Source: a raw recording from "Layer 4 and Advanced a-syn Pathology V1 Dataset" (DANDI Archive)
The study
Alpha-synuclein preformed fibrils, which seed Lewy-like aggregates, were injected into mouse primary visual cortex (V1), and neuronal calcium was imaged there in vivo, in layer 4 at 3-6 months and in Thy1-jRGECO1a mice at 11-13 months.

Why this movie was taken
It is one of many runs collected to follow V1 activity, here at the late stage; nobody chose it for what it shows. Live Thy1-jRGECO1a mouse 1165, 13 months after injection; fibrils or control is not stated. Two-photon imaging of jRGECO1a, a red calcium indicator in excitatory neurons that brightens when they fire and does not label aggregates. The run is labelled DG, read as drifting gratings; stimulus times are not stored. Left: fluorescence. Right: the same field as dF/F above each pixel's 30th percentile in this clip, black 0% to white +21%; fine speckle is noise, embossed edges are tissue motion. Excerpt of raw frames 800-1399 of 1500 at 10 Hz, four averaged per frame (0.4 s), 0-59.6 s on the clip clock. Rigidly aligned, smoothed in time and space; bleaching not corrected. Scale not recorded.

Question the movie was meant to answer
Does fluorescence in this V1 field change during a visual stimulation run, and if so where, when, and in single cells or across the field?

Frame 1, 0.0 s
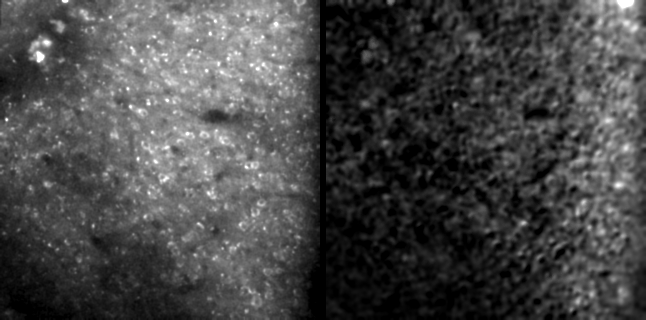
This is a patch of excitatory neurons and their neuropil in the V1 of a living mouse. Many cell bodies appear as rings because jRGECO1a fills the cytoplasm and is largely excluded from the nucleus. The haze between them comes from densely packed dendrites and axons, and the elongated dark gap among the cells is probably a blood vessel. The many small bright puncta may be processes cut in cross-section or indicator held in lysosomes, where jRGECO1a accumulates in Thy1 lines (PMC6181368); the bright clump beside a shadowed region is unidentified.

When a neuron spikes, calcium enters through voltage-gated channels, binds the indicator and brightens it. The signal then fades quickly: in V1 neurons of Thy1-jRGECO1a mice it halves in about 0.11-0.18 s (PMC6181368). In healthy mouse V1, drifting gratings drive tuned cells along with neuropil activity that is more reliable than that of single cells (PMC5519560). This run can show whether such activity persists at this late stage, but not whether aggregates are present.

At the start, the population is already above baseline. Calcium signal is raised by about 8% in a broad band along the shaded border, about 4% in the interior and 2% on the far side, with a few compact spots inside the band that could be active somata. The rise is mostly diffuse, so shared neuropil activity, a small shift in tissue depth and early bleaching all remain possible. One frame cannot link it to a grating.

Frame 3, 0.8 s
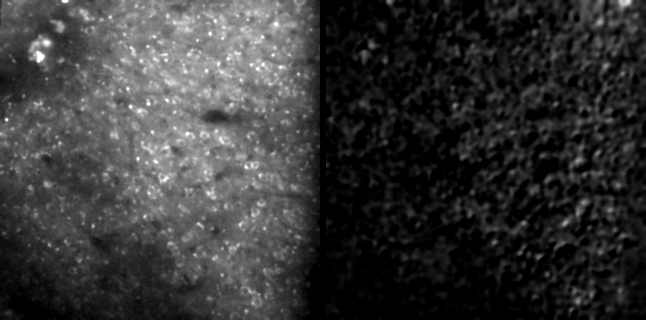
The raised signal along one side of the field collapses within 0.8 s, taking the diffuse haze and most compact spots down together, while no cell body clearly brightens to replace them. This rules against bleaching as the main cause, since bleaching would be slower and would not begin abruptly so far into a recording.

A shared burst of activity in local neurons and their processes could be ending: calcium is pumped out of the cytoplasm, jRGECO1a releases it, and fluorescence falls well within this time. The alternative is tissue settling back after a small movement, but cell bodies and puncta keep almost the same position and contrast while the haze along the border falls by about 6%. A change of depth large enough to dim the band should have altered them too. The dark patch at the presumed vessel fades simply because the tissue around it dims, so it does not show movement. Without a stimulus time, the fall cannot be called the end of a grating response.

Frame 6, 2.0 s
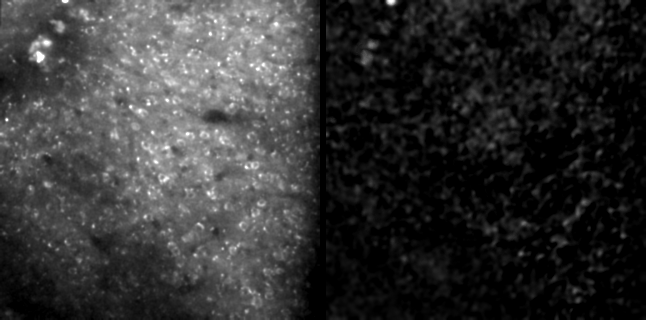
The population settles further toward baseline: the signal left along one side of the field keeps fading, mostly by 1.2 s, and no cell body shows a clear transient of its own. The paired light and dark edges around cells weaken as well, but mainly after the haze has gone. A little residual tissue movement therefore overlaps this period without explaining the fall, and calcium clearing from neuropil remains the simpler reading.

A faint, diffuse rise becomes clearer by 1.6 s in the tissue beside the presumed vessel and persists at 2.0 s. It covers many cells' worth of neuropil without picking out individual somata, so weak shared input to local dendrites and axons is possible. A slight change in focal depth could look the same, and the amplitude is only a little above the noise.

The structure at the field's edge near the bright clump also brightens sharply, but a small shift bringing more of it into view is a likelier cause than spiking.

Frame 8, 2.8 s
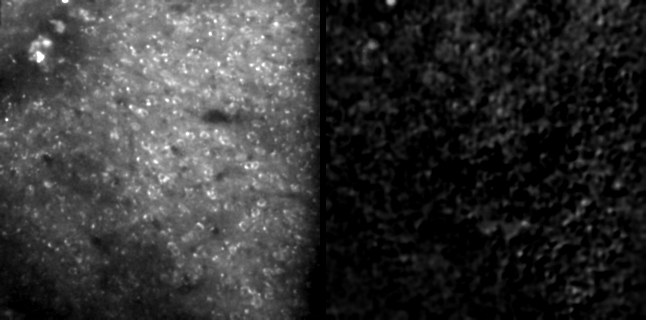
The population stays close to baseline, with no cell body showing a clear, isolated calcium transient. The faint diffuse rise beside the presumed vessel weakens and breaks up by 2.8 s, so it lasted only about a second. That duration would suit a brief, weak shared input to local dendrites and axons, with calcium then being cleared, but a small change in focal depth would look much the same.

One small, smooth patch among the cell bodies farther from that vessel is faint at 2.0 s, clearer by 2.4 s and still present at 2.8 s. Its persistence makes noise less likely. It does not follow a single ring-shaped soma, so it could be local neuropil or an out-of-focus process, or tissue shifting around a nearby dark gap.

Fine paired edges return across the cells near the shaded border at 2.8 s, suggesting renewed slight tissue movement rather than many neurons firing together.

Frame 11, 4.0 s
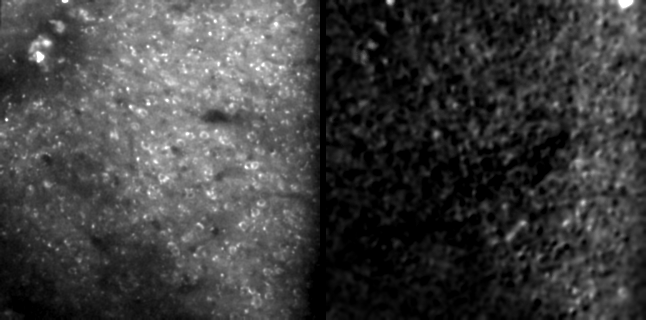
A second rise sweeps the band along the shaded border, showing that this side of the field changes repeatedly. Signal climbs by 3.2 s, peaks at 3.6 s and is already falling at 4.0 s, with a weaker diffuse rise reaching past the presumed vessel. It is spread across neuropil and many cells. One compact cell body near the border's far end is an exception: it brightens with the band but stands out most at 4.0 s, about 16% above its surroundings, as the haze falls. Shared input driving local dendrites and axons, followed by calcium clearance, would suit the roughly one-second time course.

A change of focus or illumination is a weaker explanation. The haze along the border gains about 11% over the preceding low, yet somata and puncta keep the same contrast and position; a change of illumination would scale them with the haze and a change of depth would alter their pattern. The band's inner limit is straight in places and a bright structure appears at the nearby corner, so effects of alignment or optics at the field's edge are still mixed in.

A short, elongated streak persists by the dark gap where the smooth patch was. It may be a cell or process, but displaced edges are likelier than spiking.

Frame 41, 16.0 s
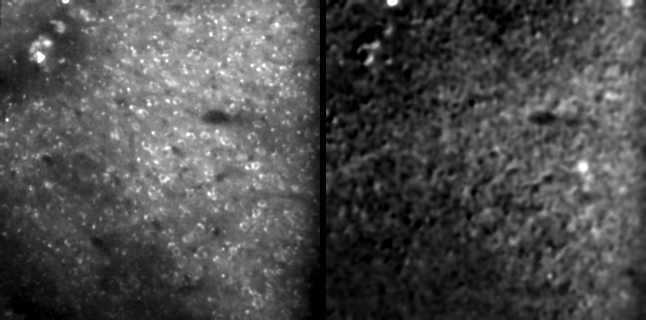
The population goes through three more shared highs, at 7.6, 11.6 and 15.6-16.0 s, and one neuron gives the clearest single-cell candidate so far. With the high at 3.6 s, these peaks are 4.0 s apart to within a frame. The 7.6 s high is the strongest yet, raising the band by about 16% over the preceding low.

The neuron is a compact, soma-sized spot near the presumed vessel, coinciding with one of two adjacent bright cell bodies. It begins to rise at 15.2 s, is clear by 15.6 s and stands about 15% above its surroundings at 16.0 s, with no matching dark edge, so a spike burst raising calcium is likely. Another cell body, near the border's far end, peaks at 12.4 s, 0.8 s after the shared high and about 28% above its surroundings. The border also holds a spot that is brightest at 7.6-8.0 s.

The highs look like neuropil. Somata and puncta scarcely change contrast while the haze rises, arguing against a change in illumination or depth, and the presumed vessel gains much less light than the tissue beside it, arguing against stray light alone. True movement looks different: near 10.4 s cell edges are embossed and the border strip drops below its baseline. Such a regular spacing suits a repeated input, but without stimulus times it cannot be tied to gratings.

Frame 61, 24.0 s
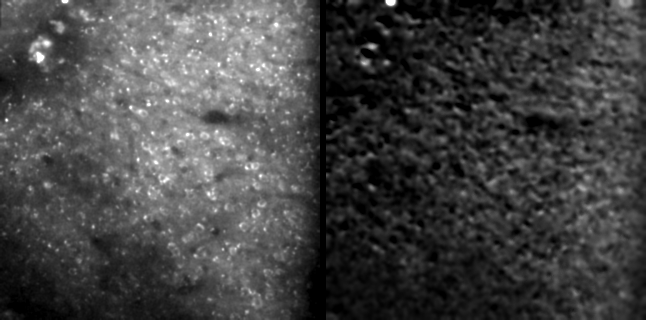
The population rises and falls together twice more. Signal peaks at 19.6 s, is nearly gone by 20.8 s and stays low through 22.4 s. It climbs by 23.2 s, peaks at 23.6 s and is fading at 24.0 s. Peaks at 3.6, 7.6, 11.6, 15.6, 19.6 and 23.6 s keep the 4 s rhythm strict, as expected if a repeating input drives neuropil whose calcium clears between bouts. Gratings could supply it, but that is a guess.

The neuron that lit up at 16 s fades by 16.8 s and hardly stands out in either high. A repeating tissue shift should have revealed it again, so a spike burst now looks likelier; an orientation-tuned or sparsely firing cell would behave this way. At 19.6 s the other body of that bright pair brightens slightly, about 8% above its surroundings. A smaller spot a little farther off brightens at 20.0-20.4 s and again at 23.6 s, too weakly to call a cell. The cell body near the border's far end fires again at 20.0 s, 0.4 s after the shared high.

Movement is present but does not set the rhythm. A patch on the presumed vessel's edge shows in the lows near 18.4 and 22.0 s, yet the fine pattern of cells is as alike between a high and the next low as between two lows, so the tissue is not cycling through focus.

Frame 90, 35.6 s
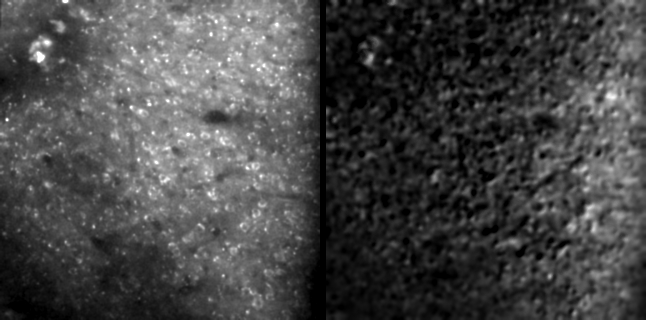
The population is still cycling, with shared highs at 27.6, 31.6 and 35.6 s. That extends the 4 s spacing. Smaller rises at 26.0-26.4 and 33.6-34.0 s fall about midway between highs, so a second, weaker phase of the drive is possible.

Two single-cell candidates stand out. A ring-shaped cell body near the far end of the border climbs to about 30% above its surroundings at 32.4 s, after the shared high has peaked, and is gone by 33.2 s; this cell has brightened late in several earlier highs, as a neuron with its own spiking would. A second compact spot near the border brightens at 26.0-26.4 s, when its neighbours are weak, again at 33.6 s, outlasts the surrounding band at 34.0 s, is nearly lost by 34.4 s and returns in the same place at 35.6 s. Calcium raised by repeated spike bursts would suit this.

Movement and activity come apart here. In the 31.6 s high the tissue is smooth and the cells sit almost exactly where they did in the preceding low, yet the band has risen by about 7%. From 34.0 s cell edges are embossed, and by 35.2 s a dark diagonal streak appears beyond the presumed vessel, probably a displaced process or capillary, so movement adds to the later rise.

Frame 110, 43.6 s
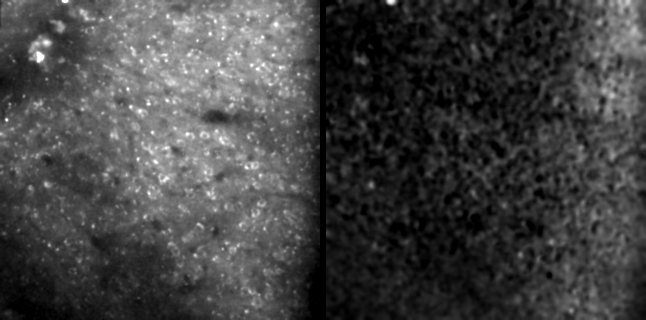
The population goes through two more shared highs, at 39.6-40.0 s and 43.2-43.6 s, separated by a near-complete low at 40.8-41.6 s. With 31.6 and 35.6 s, these keep the 4 s spacing, so the 33.6 s rise is an extra event between beats rather than evidence against a regular drive.

The latest rise has two steps: tissue around the presumed vessel lifts faintly by 42.0 s, then the shaded border overtakes it by 43.2 s. A similar order preceded the 3.6 s high. Neuropil could be recruited in sequence; tissue sliding through focus is less likely, because the cells keep their fine pattern through the rise.

The clearest movement of this stretch comes off the beat, at 37.2 s: bright crescents edge the clump, cells look smeared and the border falls below its baseline, the opposite of a high. At 39.6-40.0 s the vessel is dark with one bright rim, so a smaller shift is mixed into that high, whereas at 43.6 s the border is raised with weaker embossing, which favours calcium activity. The ring-shaped cell near the border's far end stands out at 36.0 s. The border spot seen at 35.6 s is not distinct in the 39.6 s high and returns weakly at 43.6 s, compatible with a neuron firing on only some cycles.

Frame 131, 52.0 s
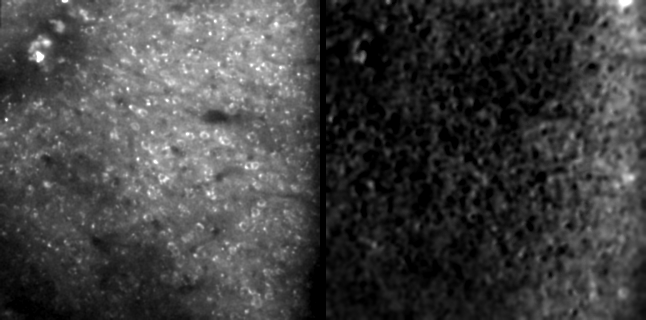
The population completes two more highs, at 47.6-48.0 s and 51.6 s, with a return to near baseline at 49.6-50.0 s between them. Signal climbs again by 51.2 s, peaks along the shaded border at 51.6 s and is already falling at 52.0 s. The peaks keep the 4 s rhythm from 43.6 s. Repeated input followed by calcium clearance fits: at 51.6 s the border gains about 13% over the preceding low while somata and puncta keep their contrast, so a change of focus or illumination is a poor explanation.

The decline after the 47.6-48.0 s high is mixed with movement. Near 48.4 s cells look streaked, the bright clump gains crescent edges, and the border darkens before the interior, so the lingering interior signal is poor evidence of firing.

A compact spot near the border is a strong new single-cell candidate, away from the faint spot at 43.6 s. It rises by 51.2 s, stands about 23% above its surroundings at 51.6 s and fades at 52.0 s, as a brief spike burst would. It lies beside a dark streak, probably a vessel, so a small local shift could add to it, but the neighbouring cells stay in place.

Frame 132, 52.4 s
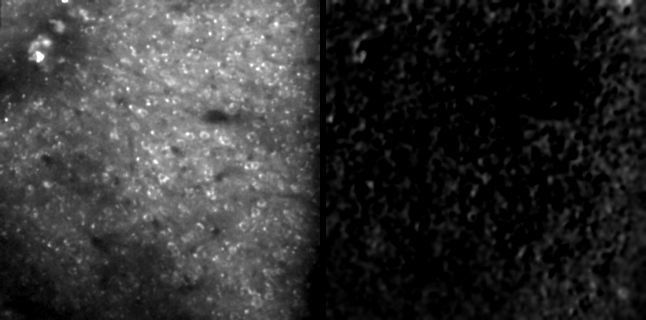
The population drops back to its low state within 0.4 s: diffuse signal collapses along the shaded border and fades across the interior, leaving a weak remnant near the border. This is 0.8 s after the 51.6 s peak, so the high was brief, like the one at 3.6 s. Calcium clearance from neuropil after a shared input suits the fall, because the cells stay in place while the haze along the border drops about 9%.

The compact spot near the border follows a plausible calcium decay. Still about 14% above its surroundings at 52.0 s, it is almost lost at 52.4 s. In V1 neurons of Thy1-jRGECO1a mice the signal halves in about 0.11-0.18 s (PMC6181368), so a short burst would leave little tail by now. A spike burst therefore remains the likelier reading. The ring-shaped cell near the border's far end still stands out, about 13% above its surroundings, having peaked after the shared high as it did before.

Tissue on one side of the presumed vessel falls lowest, while the other side keeps faint patches, but the straight limits of this dark area suggest an image-processing effect rather than selective silencing of neurons.

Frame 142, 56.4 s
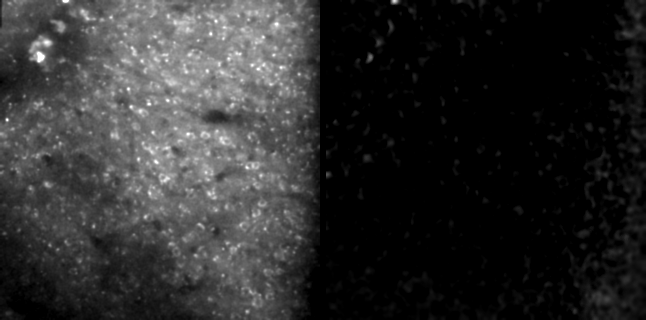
The population passes through another low and shared high, then returns to baseline. Calcium signal is minimal at 53.2-53.6 s, rises by 55.2 s, is strongest at 55.6 s and is gone from nearly everywhere but the shaded border by 56.4 s. This high comes 4 s after the one at 51.6 s, so the rhythm holds, though it is one of the weakest of the series.

Its shape is new: tissue brightens first in an oblique band across the field, which strengthens in place while the border joins in. A shared input to a strip of neuropil is possible. The band passes over the presumed vessel, but that dark gap also carries out-of-focus light from surrounding neuropil, so its brightening does not argue against calcium. Cells keep nearly the same contrast and position through the rise, which makes tilted tissue moving through focus a weaker explanation, although short, similarly oriented streaks at 54.4 s show that some movement preceded it.

A bright, soma-sized body far from the border stands out within the band and is lost by 56.4 s. It starts to rise by 54.4 s and is most distinct at 55.2 s, about 9% above its surroundings, ahead of the shared peak. That lead suits a neuron firing on its own, but the rise is slow and small, so it stays provisional.

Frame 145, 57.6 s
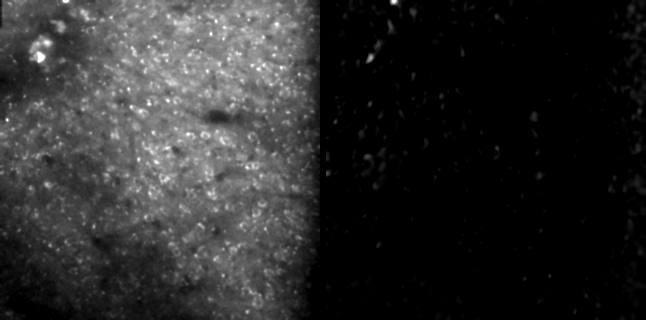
The population settles into the low state of its cycle, with no cell body showing a clear calcium transient. The remnant along the shaded border thins by 56.8 s, shrinks to a narrow strip by 57.2 s and then barely changes. Most of the fall is fast, as expected for calcium clearing from neuropil after the 55.6 s high; the narrow strip that stays is more likely an edge effect.

Several small marks persist or strengthen as the diffuse signal disappears. A patch on the presumed vessel is back by 57.6 s, and crescents sharpen along the edges of the bright clump. Neither looks like neuronal firing. They accompany a small sideways displacement of the tissue that begins at about 56.8 s and is still present at 57.6 s, so this is a lasting shift rather than a swing of the cycle. The faint specks elsewhere are mostly too small to be somata.

Black here means only at or below each patch of tissue's own baseline, so ongoing firing could be hidden in the low.

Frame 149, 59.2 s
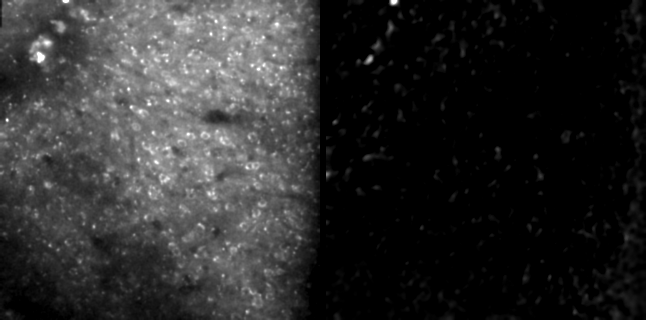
The population stays in its low state: calcium signal is near baseline through 58.4 s, then lifts only slightly along the shaded border by 58.8 s and 59.2 s, mainly beside the lower part of the field. The border has gained less than half a percent, whereas earlier highs brought it up by about 4-13%. The next high is due near 59.6 s, and at the same point before the 55.6 s high the border had already risen clearly, so this cycle is running late or weak. The small shift of the tissue that began near 56.8 s persists, and fine streaks and edge marks multiply across the cells, so part of even this slight lift may be displacement.

A faint, ring-like, soma-sized mark appears beside the presumed vessel only at 59.2 s. Its shape suits cytoplasmic indicator, but one weak frame cannot establish firing. Two small spots nearby hold almost steady for over a second, unlike a decaying transient.

Overall, this V1 field changes repeatedly and mostly together, in the haze between cells more than in the cells. That points to shared neuropil activity with movement added on some cycles, but no single high can be assigned to a grating.

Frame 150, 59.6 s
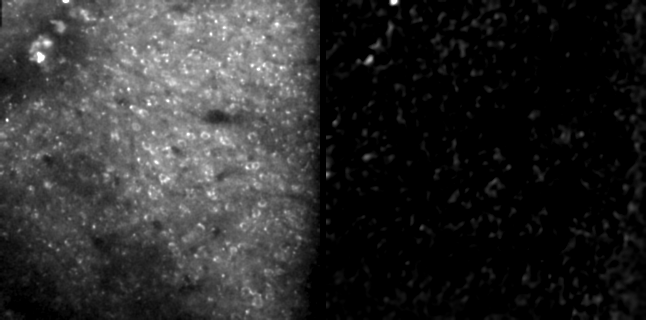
The population stays near baseline as the clip ends, with only a weak, patchy rise in calcium signal along the shaded border and faint flecks multiplying across the field. The flecks resolve into no set of cells, and temporal smoothing has fewer neighbouring frames at the clip's end, so much of this is probably noise rather than many neurons starting to fire.

The ring-like mark beside the presumed vessel breaks into streaks within 0.4 s, which weakens it as a firing soma: cytoplasmic calcium should keep the cell's outline as it rises or decays. A new open ring appears farther into the field, but one dim frame cannot separate a neuron from a displaced edge.

A shared high was due about now, 4 s after 55.6 s, and the border is only about half a percent above baseline, far below every earlier peak. This cycle is late, weak or missing, and the clip ends before showing which. A variable neural response, a pause in whatever drives the rhythm, or masking by the shifted tissue could each explain it.

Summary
In this V1 field, spiking raises calcium in excitatory neurons and their neuropil, and jRGECO1a brightens. The population alternated between brief shared highs and longer lows. Fourteen highs peaked 4 s apart from 3.6 to 55.6 s, the strongest at 7.6 s, always greatest along the shaded border. Smaller rises near 26.0 and 33.6 s fell about midway between highs. The next high was due near 59.6 s, but the clip ended low.

The highs were mostly added haze. The border gained about 6-16% over the lows, while somata and puncta kept nearly the same contrast and position, so changes of focus or illumination are poor explanations. Repeated input to dendrites and axons, followed by calcium clearance, fits better. Tissue did move, most clearly near 10.4, 37.2 and 48.4 s, but off the beat and with the border darkening. Against this background a few cells brightened on their own: one soma near the vessel at 15.6-16.0 s, a border spot at 7.6-8.0, 26.0, 33.6 and 35.6 s, a spot at 51.6 s, and a ring-shaped cell at the border's far end on several cycles.

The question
The movie answers largely yes. Fluorescence clearly changes during the run, mostly together across neuropil and strongest along the shaded border, with sparse single-cell events on top. The 4.0 and 35.6 s frames show highs, 56.4 s the return to low, and 59.6 s a weak state when a high was due.

No high can be matched to a particular grating, because stimulus times are absent. Comparison runs make a stimulus-linked rhythm likely: 4 s cycling dominates another mouse's grating run and is weaker in two further grating runs, including one from this mouse, but is almost absent from two spontaneous runs, one of them this mouse's. Stray light from the display is not fully excluded. The movie cannot show whether pathology alters activity.

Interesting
1. The shared rhythm holds at 4 s for 13 intervals. Such regularity, and its near absence in spontaneous runs, suggests an external clock such as the stimulus cycle rather than breathing or running; confidence is moderate to high. The source of the haze is less certain. In healthy V1, neuropil follows gratings more reliably than single cells do (PMC5519560), but two other grating runs also brighten more toward the same side of the image, so an optical contribution is possible. Stimulus records and a blank, laser-off run would separate them.

2. The ring-shaped cell at the border's far end may be the best-resolved neuron here. It stands 16-30% above its surroundings near 0, 4.0, 12.4, 20.0, 32.4, 36.0 and 52.0 s, often peaking 0.4-0.8 s after the haze, and is missing from some highs, such as 55.6 s. A tuned cell responding to only some stimuli would do this; confidence is moderate. Repeated gratings of known direction, with neuropil subtraction, could test it.

3. The bright clump beside the shadowed region persists throughout, changing mainly at its edges. It could be indicator-filled debris, autofluorescent material or unhealthy cells; jRGECO1a cannot identify aggregates. Confidence in any identity is low. Spectral imaging, then histology for phosphorylated alpha-synuclein, lipofuscin and lysosomes, would test this.

